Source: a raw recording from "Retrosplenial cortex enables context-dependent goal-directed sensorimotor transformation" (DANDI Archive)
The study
Thirsty head-fixed mice learn to lick for water within 1 s of a brief deflection of one whisker, but only while one of two background noises plays; licking after a tone is always rewarded. The authors ask how context changes the flow of cortical activity from sensation to movement.

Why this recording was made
It is one of many imaging sessions, not chosen for what it shows, and may be uneventful. The left dorsal cortex of awake mouse RD044 is imaged through the cleared skull. GCaMP6f in layer 2/3 excitatory neurons (line inferred) brightens with population calcium; single cells are not resolved. One panel: dF/F, black -1.5% to white +6.4%, minus each pixel's 25th percentile in the clip. Anterior right, lateral up, midline along the bottom. Blood volume also alters brightness (uncorrected); the top right corner, outside the brain, can flicker. 200 frames, 0 to 29.85 s, each averaging 15 raw frames (0.15 s). Brown noise throughout (whisker not rewarded): whisker deflection 2.9 s, no lick; tone 10.8 s, first lick about 11.1 s, water; whisker 20.0 s, no lick; no-stimulus trial 27.3 s, no lick. Other movements are not listed.

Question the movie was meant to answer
Does cortical fluorescence change around each stimulus or trial, and if so where and when?

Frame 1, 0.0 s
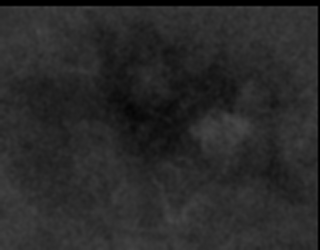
The dorsal cortex of this awake mouse is between stimuli and fairly quiet, with population calcium close to each area's own low level. Layer 2/3 excitatory neurons carry GCaMP6f, which brightens when spiking lets calcium into the cells, so each region reports the pooled activity of many cell bodies and their processes. Visual cortex lies posteriorly, retrosplenial cortex along the posterior midline, somatosensory cortex more laterally, and motor areas anteriorly.

In other work, a whisker deflection reaches the contralateral barrel cortex through brainstem and thalamus, then spreads to secondary somatosensory and whisker motor cortex; licking engages frontal and orofacial motor areas. Here brown noise signals that whisker touch goes unrewarded while the tone still pays, so the test is whether touch stays sensory while the tone recruits movement-related cortex.

Activity is not perfectly even. A frontal patch midway between midline and lateral edge, probably sensorimotor or motor cortex, sits slightly above its surroundings, while a central-to-lateral band, probably including somatosensory cortex, lies below its reference. Small spontaneous movements or ongoing fluctuations could cause this, and blood volume could contribute to the dim band. No stimulus has arrived, so this is the background for later responses.

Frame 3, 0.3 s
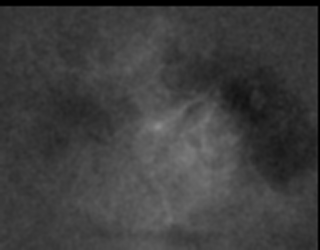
Spontaneous activity is moving between cortical areas with no stimulus present. By about 0.15 s the frontal patch has faded and a small lateral patch at mid anterior-posterior level, probably in lateral somatosensory cortex, has brightened. By 0.3 s that patch has weakened, and population calcium has risen across a broad central-to-medial territory, probably limb and trunk somatosensory cortex and neighbouring motor cortex. Lateral frontal cortex, meanwhile, has fallen further below its reference, so this is not a uniform rise in arousal.

A rise within one or two 0.15 s frames fits synchronous layer 2/3 firing better than slower blood-volume changes. Limb or postural movement could drive it, as could an internally generated wave; movement was not listed, so these cannot be separated. Thin branching lines that sharpen beside the active zone are probably surface vessels, hinting at slight brain motion, so the small bright spot along one is weak evidence of local firing.

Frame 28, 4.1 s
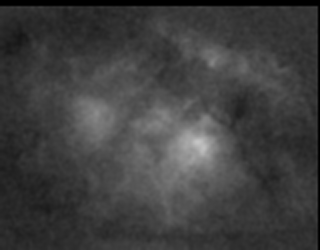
Cortical activity keeps waxing and waning across the whisker deflection, with no barrel response here that can be assigned to touch. Before the stimulus, tongue and jaw sensorimotor cortex rises together with a patch near the frontal pole at 1.1 s, then a strong medial focus, probably limb sensorimotor cortex, ignites at 1.5 s, peaks near +3.7% at 1.7 s and subsides by 2.6 s.

Around the deflection itself, whisker primary and secondary somatosensory cortex stay flat, although a very brief response could be lost in the 0.15 s averaging. What does rise is orofacial and frontal cortex: by 3.0 s, probable tongue and jaw sensorimotor cortex and anterolateral motor cortex, an area tied to licking, are about 2% up, and they stay active until about 3.9 s. Touch could contribute, as could a small face movement or a lick plan that was not executed; tongue and jaw sensory cortex had already begun rising at 2.7 s, before the whisker moved. Face somatosensory cortex just behind this territory dips to about -1% meanwhile.

A posterior patch, probably visual or parietal cortex, appears by 3.5 s, and the medial focus returns in nearly the same place at 3.9 to 4.1 s. That recurrence suggests limb or postural movement, or an internal state change, drives the focus. The anterolateral strip at 1.5 and 3.9 to 4.1 s follows the cortical margin, so brain motion could explain it.

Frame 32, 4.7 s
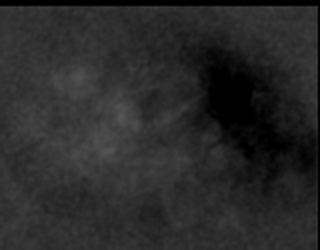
The medial burst is ending while lateral frontal cortex drops into a deep trough, so the two territories do not simply follow one shared brain state. Population calcium in the probable limb sensorimotor focus dims step by step from 4.1 s, leaves a remnant at its anterior edge at 4.5 s, and is nearly gone by 4.7 s. This fits firing that has slowed or stopped while GCaMP6f and cellular calcium decay over a few hundred milliseconds. The posterior patch also fades, leaving weak posterior and central activity.

The frontal trough, probably over orofacial sensorimotor cortex, starts as a small spot and spreads and deepens until its core is below -1.5%. Reduced ongoing firing is plausible, and other work reports orofacial motor suppression when mice withhold licking. However, this trough deepens well after the 1 s response window closed, so that link is a guess. Increased blood volume following the earlier activity could add to the dimming.

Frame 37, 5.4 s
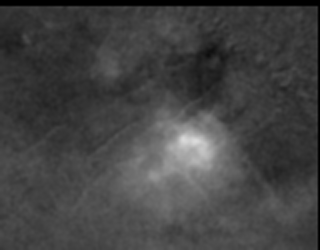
The cortex swings from a low state back into a strong medial burst, with no stimulus to trigger it: the whisker deflection was 2.5 s ago and the tone is over 5 s away. The frontal trough first widens toward the midline and posteriorly until 5.0 s, then largely lifts by 5.1 s, when patches of frontal cortex sit slightly above their surroundings and the lowest signal lies more centrally. Recovery within one 0.15 s frame is too fast for blood volume alone, so a pause in layer 2/3 firing followed by synchronous resumption now better explains much of the trough.

Weak medial-frontal activity at 5.3 s precedes an abrupt rise at 5.4 s, strongest in probable limb sensorimotor cortex, in or near the territory active at 2.1 and 4.1 s, with a halo spreading posteriorly and medially. Vessel edges and anterolateral texture sharpen simultaneously, indicating slight brain motion. A limb or postural movement is therefore a likely cause, but an internally generated burst remains possible.

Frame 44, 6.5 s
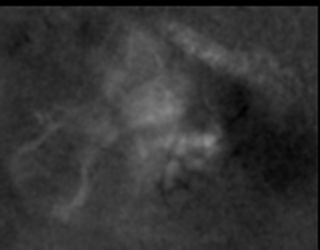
The medial burst peaks and collapses within about half a second, while activity is redistributed across posterior and lateral cortex. Layer 2/3 population calcium in probable limb sensorimotor cortex reaches the top of the scale in a small core at 5.6 s, strengthens posteromedially by 5.7 s, and has largely decayed by 6.0 s, as expected for a brief synchronous volley followed by calcium and GCaMP6f decay. A separate lateral patch, probably secondary somatosensory cortex, rises with the burst to about +2% at 5.6 to 5.9 s. A posterior territory, probably parietal or visual cortex, rises from 5.6 s and fades more slowly than the focus. These lags could reflect corticocortical spread or later movement-related input.

By 6.5 s, a weaker patch emerges just lateral to the old focus, probably in somatosensory cortex, along with a narrow remnant at its anterior edge. The frontal trough, which had lifted before the burst, reopens as the burst starts and deepens to about -1% by 6.5 s, so frontal cortex does not join. Dark branches now divide the former focus, about 1 s after its onset; vessels dilating after the activity could cause them, but slight brain motion could also sharpen vessels and the anterolateral marginal strip.

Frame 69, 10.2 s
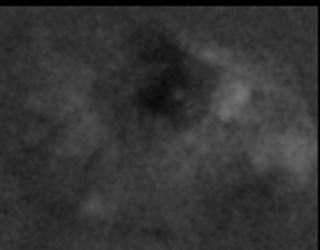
Layer 2/3 activity changes its spatial pattern repeatedly before the tone, ending with orofacial and frontal cortex, a trough at 6.5 s, among the more active regions by 10.2 s, while face somatosensory cortex just behind it has become the trough.

At 7.0 s the earlier frontal dip extends into the former medial focus, about 1.4 s after that burst peaked, and it holds until 7.5 s. Vessel dilation would fit this timing, but the focus then recovers by about 2% within one 0.15 s frame, so reduced firing probably contributes; the marginal strip brightens too, suggesting some motion. A rise over central and lateral sensorimotor cortex follows at 7.8 to 8.1 s, then weak posterior activity at 8.4 s. At 8.7 to 8.9 s, probable tongue and jaw cortex and a patch farther anterior, probably anterolateral motor cortex, become active together. Lateral and medial sensorimotor patches appear at 9.0 s, and posterior and medial sensorimotor areas dominate from 9.3 to 9.6 s.

At 10.2 s the tongue-jaw and anterior patches return. The tone is still 0.6 s away, so this cannot be its response; orofacial movement or a spontaneous fluctuation is plausible. Frontal activation after the tone must therefore be judged against an already varying baseline.

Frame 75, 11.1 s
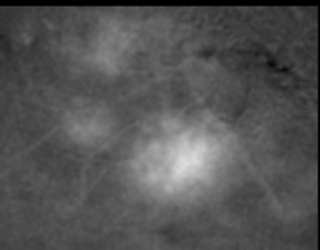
The tone drives a fast sensory response, followed by strong activation of sensorimotor cortex as licking begins. At 10.8 s, layer 2/3 calcium jumps in a compact posterolateral patch that was quiet just before, and it strengthens by 10.9 s. Its position and timing identify probable auditory cortex, making this the first clearly stimulus-locked response here. By 11.1 s this activity has weakened and spread anteromedially.

Probable limb sensorimotor cortex, weakly active before the tone, begins rising at 10.9 s and surges by 11.1 s, around the first lick. A posterior patch, probably visual or parietal cortex, joins it. Because similar medial bursts occurred without a stimulus, this one probably reflects body movement accompanying the lick rather than a tone-specific command. Lateral frontal cortex shows no comparable surge, but sharpened vessels and the dark anterolateral margin indicate brain motion that may obscure orofacial activity.

The frontal elevation noted at 10.2 s had largely faded by tone onset, so it confounds this response less than expected.

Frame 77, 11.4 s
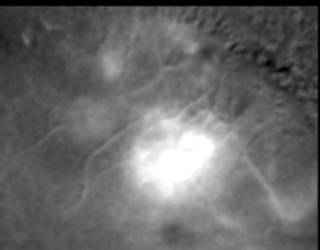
Licking is now accompanied by a steep build-up of activity in probable limb and trunk sensorimotor cortex, while the tone-linked sensory response becomes more confined. The medial burst first intensifies along an oblique band at 11.3 s, then fills in posteriorly and medially until much of it exceeds the +6.4% ceiling at 11.4 s. Such growth over 0.3 s fits continued or increasing layer 2/3 firing, with calcium accumulating faster than it clears; movement feedback from the body during licking probably contributes, and reward-related arousal may add to it.

The posterolateral activity shrinks to a compact focus at its anteromedial edge, which lies closer to secondary somatosensory than to auditory cortex, so somatosensory input during licking may be replacing the sound response. The posterior visual or parietal patch stops growing and softens, but nearly everything else is rising: tongue and jaw, whisker motor, anterolateral motor and retrosplenial territory all exceed +2% by 11.4 s. Part of this general rise is probably not calcium, because a calcium-insensitive GFP control brightens by about 1% across the field at a tone-triggered lick. Vessel edges and the lateral margin sharpen with brain motion, so a modest orofacial response cannot be separated from it, whereas the medial surge is far too large.

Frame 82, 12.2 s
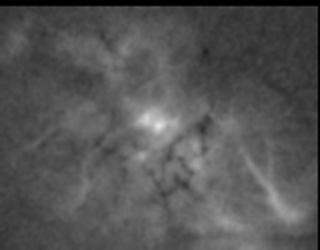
The limb and trunk sensorimotor burst ends abruptly, handing off to a small neighbouring area and leaving a vascular aftermath. Population calcium is most extensive above the ceiling at 11.7 s and breaks into separate cores at 11.8 s; the focus is still above +4% at 12.0 s, falls to about +2.7% by 12.2 s and continues down, so synchronous firing probably stopped around 11.8 s while GCaMP6f and calcium cleared. Because licking probably outlasts this (later licks are not listed), the burst may reflect a body movement at lick onset more than licking itself.

A compact patch on the lateral edge, probably somatosensory cortex, brightens from 11.7 s, approaches +6% at 11.8 to 12.0 s and is still the most active site at 12.2 s. The small posterolateral focus dissolves into a weak, diffuse band.

Dark branches appear through the former focus at 12.0 s, about 0.9 s after the burst began, and deepen. The brain margin has steadied, so dilating vessels absorbing more light now explain them better than motion. The same sequence, medial burst, lateral patch, dark vessels, followed the untriggered burst at 5.4 s, so it is not specific to the tone or reward.

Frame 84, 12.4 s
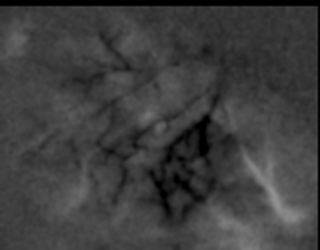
Blood flow now appears to shape the signal more than neuronal firing does, as the vessels over the recently active cortex probably dilate. From 12.2 to 12.4 s the branches crossing the former limb and trunk focus darken steadily and widen, their trunks falling below -1.5%, and finer dark branches emerge laterally and posteriorly, over probable barrel and neighbouring somatosensory cortex. In other work, local neurons and astrocytes relax arterioles about a second after firing, and the extra haemoglobin absorbs GCaMP6f light; onset about 0.9 to 1.3 s after the burst began fits. A calcium-insensitive GFP mouse develops the same kind of dark branches over medial cortex after rewarded licking, so they need no calcium change. The bright anteromedial line barely changes, arguing against fresh brain motion.

The patch lateral to the old focus drops from about +4.4% at 12.2 s to small remnants by 12.4 s, probably as calcium clears. Tissue between the vessels dims too, but decaying calcium and rising blood volume overlap there, so this is not evidence of suppressed firing.

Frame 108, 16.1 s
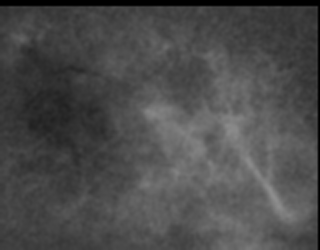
The cortex passes from a vascular aftermath, through a brief burst, into a widespread low state and out again, all without a new stimulus. The vessels over the former focus are darkest around 12.6 s, about 1.5 s after the lick-related burst began, and those over lateral somatosensory cortex around 12.9 to 13.1 s; this fits a rise in blood volume that spreads outward and has largely reversed by 13.8 s.

Layer 2/3 calcium meanwhile rises in a patch lateral to the old focus, probably somatosensory cortex, visible between the vessels by 13.4 s and about +3% at 14.1 s. Smaller patches in probable tongue and jaw motor cortex and in visual cortex follow by 14.3 to 14.6 s. Continued licking or another movement could drive this, but neither is listed here.

By 14.8 s the medial part has fallen into a trough, which engulfs central and posterior cortex by 15.5 s. A GFP control shows a similarly diffuse medial trough a few seconds after rewarded licking, so blood volume may explain much of this slow dimming, with reduced firing added. The recovery is different: the former focus climbs from -1.0 to about +2% between 15.8 and 16.1 s, several times faster than that region changes in GFP controls, so layer 2/3 firing has probably resumed, perhaps with a change in arousal or movement. A posterolateral remnant is still dim at 16.1 s.

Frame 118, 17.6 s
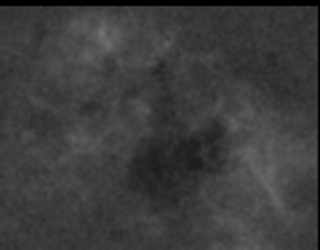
Another untriggered burst sweeps the cortex, then gives way to a shallow local trough. By 16.4 s, layer 2/3 calcium has risen across central sensorimotor cortex, broader and reaching farther laterally than the earlier medial bursts: probable tongue and jaw sensory and motor cortex, at about +3%, are now as active as limb cortex. This makes an orofacial movement, or a whole-body one, a plausible driver. A separate posterior band, probably visual or parietal cortex, rises as well. That posterior tissue had been dim at 16.1 s, and its fast reversal supports paused firing as part of the preceding low state.

The central burst holds through 16.5 s and weakens by 16.8 s. A frontal patch at the position of anterolateral motor cortex is already about +2% during the burst and stands out at 17.1 s because it outlasts the central collapse, fading only slowly. It is therefore sustained frontal activity rather than a late arrival spreading from the burst, though a bright vessel-like line crosses it.

A medial trough appears by 16.8 s, soon after the peak, and by 17.6 s covers the former limb sensorimotor focus, only a few tenths of a percent below reference. Its early, diffuse start suggests reduced firing, while rising blood volume probably helps deepen it. Weak posterolateral activity remains without a tone, so activity there is not exclusively sound-evoked.

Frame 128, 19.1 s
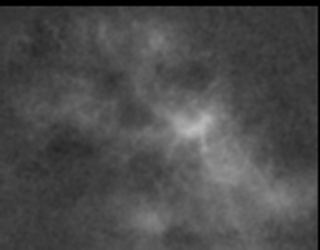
Layer 2/3 activity moves from orofacial and frontal cortex into central sensorimotor cortex, with the next whisker deflection still 0.9 s away. At 18.0 s, while the former limb focus is still in its trough, calcium rises together in a lateral sensorimotor strip, probably tongue and jaw cortex, and in a separate frontal patch, probably anterolateral motor cortex. The strip peaks near +4% at 18.3 s; the frontal patch brightens until 18.6 s. In other work these orofacial and frontal areas rise together with movement and lick preparation (PMC8285666), so an unlisted orofacial movement is plausible, as is a spontaneous event. The same pairing occurred at 1.1, 3.0 and 8.7 s.

By 18.8 s both fade as a narrow band appears along the lateral edge of the old limb focus, broadening into a compact focus by 19.1 s with a smaller medial patch. This could be corticocortical spread or successive movement of face and body. Bright vessel branches suggest slight brain motion, but the focus outgrows them, so local firing probably dominates. The coming touch therefore meets an already active cortex.

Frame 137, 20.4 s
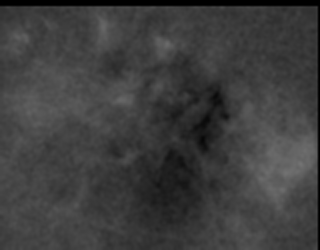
The second whisker deflection, at 20.0 s, arrives as a spontaneous burst is dying away, and no distinct touch response emerges. Before it, layer 2/3 calcium spreads from the compact focus into an oblique band across probable limb sensorimotor cortex by 19.5 s, joined by posterior visual or parietal cortex and an anterolateral strip. The band peaks at 19.7 s, persists with the posterior patch at 19.8 s, then fades by 20.1 s; this decline begins before touch could cause it. Body movement with arousal is a plausible driver, though the strip follows the brain margin and may partly reflect motion.

By 20.4 s dark branches cut through the former band, about 1 s after the burst built up, fitting vessel dilation; diffuse medial dimming probably adds reduced firing. Against this general fall, tongue and jaw motor cortex holds its level until about 20.3 s and a patch at probable anterolateral motor cortex rises by about half a percent. Touch could contribute, but similar frontal activity occurred without it at 17.1 and 18.0 s. The falling baseline could hide a small or brief barrel response.

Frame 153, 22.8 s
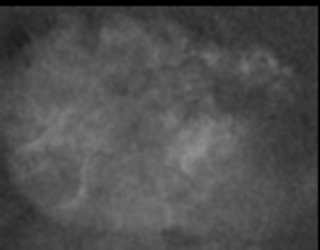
Layer 2/3 activity drops into a deep trough over tongue-jaw and limb sensorimotor cortex, rebounds, and then builds into a broad posterior and central rise. At 20.7 to 20.9 s, 0.7 to 0.9 s after the whisker deflection, the trough reaches below -1.5% from lateral to medial sensorimotor cortex, while probable barrel cortex is not depressed and by 20.9 s a compact frontal patch at the trough's edge is active. By 21.1 s the diffuse part has lifted, leaving thin dark branches. That rapid recovery suggests paused firing followed by resumption, with slower vessel dilation beneath. Withheld licking could contribute, but similar troughs occurred without touch.

Activity then appears in lateral and posterior-central patches, strongest in probable visual or parietal cortex at 21.3 s, continues in frontal cortex at 21.6 to 21.8 s, and forms a focus in probable limb sensorimotor cortex at 22.1 s that fades by 22.4 s. By 22.8 s the focus returns within a rise spanning visual, parietal and somatosensory territory, probably from movement or arousal with no stimulus due. Sharpened vessels and a dark posterior margin suggest brain motion adds to it.

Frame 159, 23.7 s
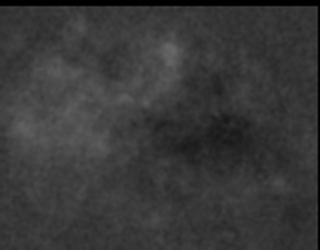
The broad rise narrows into a concentrated burst, then collapses within about half a second. By 22.9 s, layer 2/3 calcium is highest in a compact core of the probable limb sensorimotor focus, which stays bright through 23.3 s while surrounding cortex dims. A second patch just lateral to it, probably face somatosensory cortex, strengthens by 23.1 s, peaks near +2% at 23.3 s and remains separate. Successive or combined movement of limb and face could drive both, as could a spontaneous event. The straight-edged frontal dimming at 22.9 s is probably optical rather than neuronal.

Both foci weaken by 23.4 s and have gone by 23.6 s; by 23.7 s the former limb focus is a shallow, diffuse trough of about -0.5%. Such a fast drop fits synchronous firing that stops, with rising blood volume perhaps deepening the dip, but it does not show that the neurons are silent. Posterior cortex, probably visual or parietal, keeps moderate activity from 23.4 s and outlasts the burst, as after the one at 5.4 s, and a small lateral patch appears by 23.7 s, all without a stimulus.

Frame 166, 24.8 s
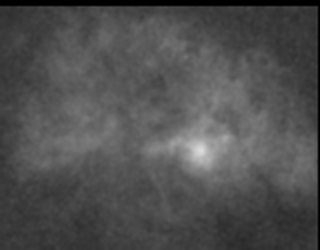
The limb sensorimotor network goes from a local low into another burst, with no stimulus due until 27.3 s. The trough left by the last burst deepens to about -0.8% by 24.0 s, while layer 2/3 calcium rises around it in a small patch at its posterolateral edge, probably the front of barrel cortex, and in medial frontal cortex, probably whisker motor. By 24.3 s a compact focus near +3% occupies the former trough. Blood volume could not reverse that fast, so paused firing probably made up much of the low, and neurons then resumed together.

The focus holds through 24.4 s, then brightens to about +4.5% and extends posteriorly by 24.8 s, suggesting continued firing. Posterior cortex, probably visual or parietal, rises by 24.4 s and spreads weakly, while frontal cortex recovers last. Body movement with arousal is plausible, as is a spontaneous event. The brief anterolateral strip at 24.3 s follows the brain margin, and a dark vessel-like line edges the frontal dimming, so brain motion probably contributes to both.

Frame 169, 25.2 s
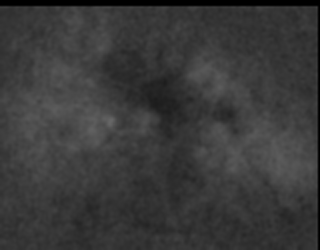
The limb sensorimotor burst ends within about 0.4 s, leaving weaker activity in frontal and posterior cortex while a new trough opens lateral to it. Population calcium in the focus drops from about +4.5% at 24.8 s to +2.5% at 24.9 s, about a third of its peak by 25.1 s and little more than background by 25.2 s, so synchronous layer 2/3 firing probably stopped soon after 24.8 s, with calcium and GCaMP6f then clearing. Tissue just anterior to the focus and frontal cortex, probably including anterolateral motor cortex, fade more slowly, as does posterior visual or parietal cortex. Posterior activity again outlasts the medial burst, as after 5.4 and 22.8 s.

The trough starts in central-lateral cortex, probably face somatosensory cortex just anterior to the barrel field, as a relative dip at 24.9 s, and reaches about -0.5% by 25.2 s. It lies mainly beside the former focus rather than over it, so blood volume following the burst explains it poorly; reduced firing is more likely, though vessel dilation may add. A small separate dip appears in frontal cortex by 25.2 s. No stimulus is due for 2 s.

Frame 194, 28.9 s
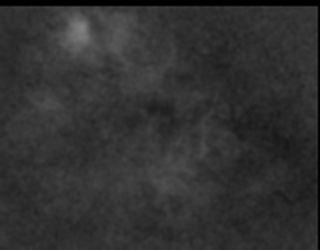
The limb sensorimotor network bursts twice more, and the second burst falls in the no-stimulus trial (from 27.3 s), so it needs neither touch, tone nor a registered lick. Layer 2/3 calcium rises in a small focus from 25.5 s, peaks with wider posterior and medial activity around 26.4 s, and shrinks to remnants by 27.0 s.

At 27.5 s, just after the blank trial begins, probable tongue and jaw cortex flashes to nearly +3% together with a frontal patch, probably anterolateral motor cortex, and fades within about 0.3 s. Because nothing was presented, the similar rise after the first whisker deflection need not have been caused by touch. By 27.8 s a trough of about -1% sits in face somatosensory cortex lateral to the focus while posterior patches are active; paused firing probably contributes, with some added blood volume. The limb focus returns stronger, near +4%, at 28.2 to 28.4 s and has almost gone by 28.9 s, strengthening the case that movement or internal state drives it. The anterolateral strip brightens with both peaks, fitting combined face and body movement, though brain motion probably contributes.

At 28.5 to 28.8 s, posterolateral patches over probable auditory cortex reach about +2.5%, as strong as after the tone, and a compact one remains at 28.9 s. With no tone, this is probably spontaneous, movement-related or a response to self-made sound.

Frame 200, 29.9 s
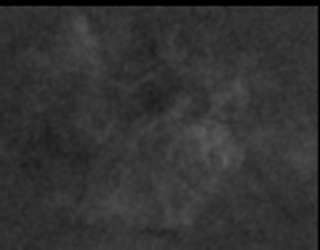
The limb sensorimotor network fires again about 2 s into the no-stimulus trial, next to tissue that has just gone low. Lateral to the focus, a trough in probable face somatosensory cortex, just anterior to the barrel field, deepens abruptly to about -1.1% at 29.1 s and largely lifts by 29.4 s. Blood volume changes too slowly for this, so paused layer 2/3 firing probably dominates. The medial focus rises by 29.3 s, before that recovery is complete, so neighbouring areas are again not sharing one state.

The focus peaks near +2.4% at 29.4 s, then falls by half at 29.6 s to weak frontal-edge activity, as synchronous firing stops and calcium clears. The posterolateral activity near the probable auditory site weakens until 29.3 s, brightens again to about +2.2% with the limb focus at 29.4 s, when it broadens anteriorly, and fades by 29.9 s. Its rise together with the limb focus suggests movement or self-made sound, though spontaneous firing is possible. With no tone and a similar strength, only the abrupt onset at 10.8 s ties activity there to the tone. Posteromedial cortex dims slightly meanwhile, so the burst is not global.

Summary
Layer 2/3 neurons in this awake mouse's dorsal cortex fire in brief, regional bursts that GCaMP6f reports as population calcium. A medial focus, probably limb sensorimotor cortex, burst repeatedly, including at 1.7, 4.1, 5.6, 23 and 24.8 s, none tightly following a stimulus. Posterior visual or parietal cortex often joined and sometimes outlasted it. A second pattern, probable tongue-jaw cortex with anterolateral motor cortex, appeared at 1.1, 3.0, 8.7, 18.3 and 27.5 s. Between bursts, frontal or face somatosensory cortex fell into troughs, some lifting within 0.15 to 0.3 s, which suggests paused firing. The tone at 10.8 s activated probable auditory cortex; the medial focus began rising at 10.9 s, surged around the first lick at 11.1 s, exceeded the scale by 11.4 s, was still above +4% at 12.0 s and had collapsed by 12.3 s. Dark branches spread through it from 12.0 s, probably dilating vessels, darkest near 12.6 s there and near 13 s more laterally. Further bursts followed before the second whisker deflection and in the no-stimulus trial, at 28.4 and 29.4 s. By 29.9 s the cortex was again fairly quiet. Body movement or internal state probably drives much of this, but neither was recorded here.

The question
The movie answers this partly. The tone gave the clearest change: probable auditory cortex brightened abruptly at 10.8 to 10.9 s, then medial sensorimotor cortex surged from 11.1 to 11.7 s. That surge coincided with licking, and the same focus also rises around the first lick on whisker trials in another recording of this mouse, but similar bursts without stimuli or registered licks mean it cannot be assigned to tone, lick or reward. Neither whisker deflection (2.9 and 20.0 s) gave a distinct barrel response, although barrel or secondary somatosensory responses are visible at this time resolution in another mouse; the second deflection fell on a fading burst. Orofacial and anterolateral motor cortex rose just after the first deflection, but the rise had begun before it and a similar one occurred in the no-stimulus trial. That trial also contained bursts at 28.4 and 29.4 s and posterolateral activity as strong as after the tone. With one tone, two deflections, one context and uncorrected blood volume, a small touch response or a context effect cannot be judged.

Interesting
First, the medial focus recurs in much the same place whether or not a stimulus occurs, and posterior cortex sometimes outlasts it (23.7 and 25.2 s). It could reflect a repeated limb movement with arousal or corticocortical spread. The recurrence is clear; the cause is uncertain. Limb, face and pupil video, aligned to many bursts, would test it.

Second, neighbouring areas can hold opposite states: at 29.1 to 29.4 s face somatosensory cortex dipped and recovered as the medial focus rose. This could be local inhibition or withdrawn input. Calcium-insensitive GFP controls show much slower local changes in this central region, so I am moderately confident that firing pauses; simultaneous electrode recordings with haemodynamic correction would test it.

Third, dark vessel branches follow some bursts by about 1 s, most strikingly after the strongest one (12.0 to 13.1 s). A GFP control shows the same kind of branches, then a diffuse medial trough, after rewarded licking, so these signals need no calcium change. Dilation may scale with firing. I am fairly confident of dilation, less so of scaling. Reflectance imaging of haemoglobin alongside calcium would test both.

